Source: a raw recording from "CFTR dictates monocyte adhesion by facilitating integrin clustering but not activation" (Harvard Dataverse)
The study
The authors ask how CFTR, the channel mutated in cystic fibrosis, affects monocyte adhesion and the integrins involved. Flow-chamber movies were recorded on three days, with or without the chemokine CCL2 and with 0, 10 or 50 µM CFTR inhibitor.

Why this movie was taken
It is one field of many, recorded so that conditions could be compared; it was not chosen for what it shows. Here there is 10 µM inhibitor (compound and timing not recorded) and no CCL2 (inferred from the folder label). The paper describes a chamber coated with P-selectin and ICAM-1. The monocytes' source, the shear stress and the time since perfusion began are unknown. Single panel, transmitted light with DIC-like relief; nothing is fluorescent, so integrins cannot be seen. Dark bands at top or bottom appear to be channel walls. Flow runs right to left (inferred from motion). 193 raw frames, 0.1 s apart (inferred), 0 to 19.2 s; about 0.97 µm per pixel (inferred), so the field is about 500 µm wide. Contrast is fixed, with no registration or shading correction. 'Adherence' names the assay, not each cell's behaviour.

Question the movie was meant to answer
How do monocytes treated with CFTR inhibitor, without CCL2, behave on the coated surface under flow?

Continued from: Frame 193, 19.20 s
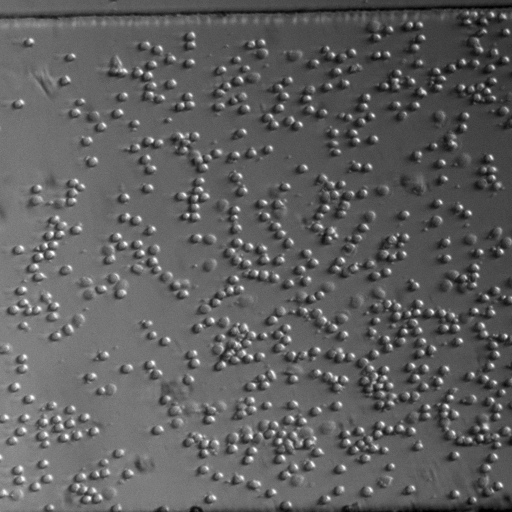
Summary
Monocytes rolled through the chamber on bonds that keep breaking and re-forming, probably PSGL-1 with the P-selectin coating. Round single cells crept steadily throughout. Isolated cells followed across the frames from 0 to 19.2 s moved about 30–40 µm, roughly 2 µm/s, while others were faster, and neither their speed nor the share that held still changed over the recording. Flattened, disc-like cells stayed fixed.

Clumps behaved differently. They held, blurred, slipped about 15–50 µm, mostly within tenths of a second, then were caught by slow neighbours or discs. The clearest example is the heap that entered at about 4.2 s. It slipped at 6.0–6.4 s, 8.4–8.7 s and 13.2–13.6 s, stacked by 16.3 s, failed after 16.6 s, spread by 17.7 s and stacked again by 18.9 s. It covered some 250 µm at about 17 µm/s, several times faster than the single cells it passed, losing and gaining members on the way. Probably raised cells add drag while only the lowest cells share it through surface bonds. Some slips flattened heaps, others built them, and the process was still cycling at 19.2 s. Further aggregates arrived at the upstream edge.

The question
This movie answers the question partly. With 10 µM inhibitor and no CCL2, most monocytes roll slowly, in a mix of steady creeping and group slips with recapture. Displacement of single cells between 0, 5.8, 11.2, 15.1 and 19.2 s shows the rolling; 16–18 s shows the slips. A minority is firmly held: the discs, and roughly a tenth of the round cells, including one on the downstream side that keeps its place in all five frames. Round cells did not visibly spread or shift to arrest.

The movie alone cannot say whether the inhibitor or the missing CCL2 causes this, and integrins are not visible. Short same-day fields help: untreated cells without CCL2 also rolled, at about 2–3 µm/s, whereas about 95% of round cells with CCL2 and the same inhibitor dose held still. Rolling therefore does not need the inhibitor, and at this dose CCL2 was still followed by arrest. These are only one or two fields per condition, and the untreated ones held far fewer cells, so small inhibitor effects cannot be judged.

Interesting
First, flattened cells repeatedly gained and lost rolling cells, as in the losses at 4.8 s and the gain at 11.2 s. They may be spread monocytes, and could be weak capture sites or mere obstacles. I am confident of the pattern, but unsure of their identity or adhesiveness. Membrane staining and blocking L-selectin or PSGL-1 would help separate these.

Second, heaps held and then failed together, which suggests load shared by a few bonds. Many holds lasted about 0.2–0.5 s, but one heap that entered near the lower wall only crept for about 2 s before it slipped at 15.1 s. I am fairly confident of the timing in several heaps, but the cause is a guess. Stepping the shear stress and varying P-selectin density should change the holding time if it is right.

Third, rolling cells often formed columns and chains, conspicuous at 15.1 and 19.2 s. Slow cells may brake those behind or beside them, by contact or by altering local flow. I am moderately sure that chains recur, less sure that they exceed chance. Comparing spacing with randomised positions, at several cell densities, would test this.

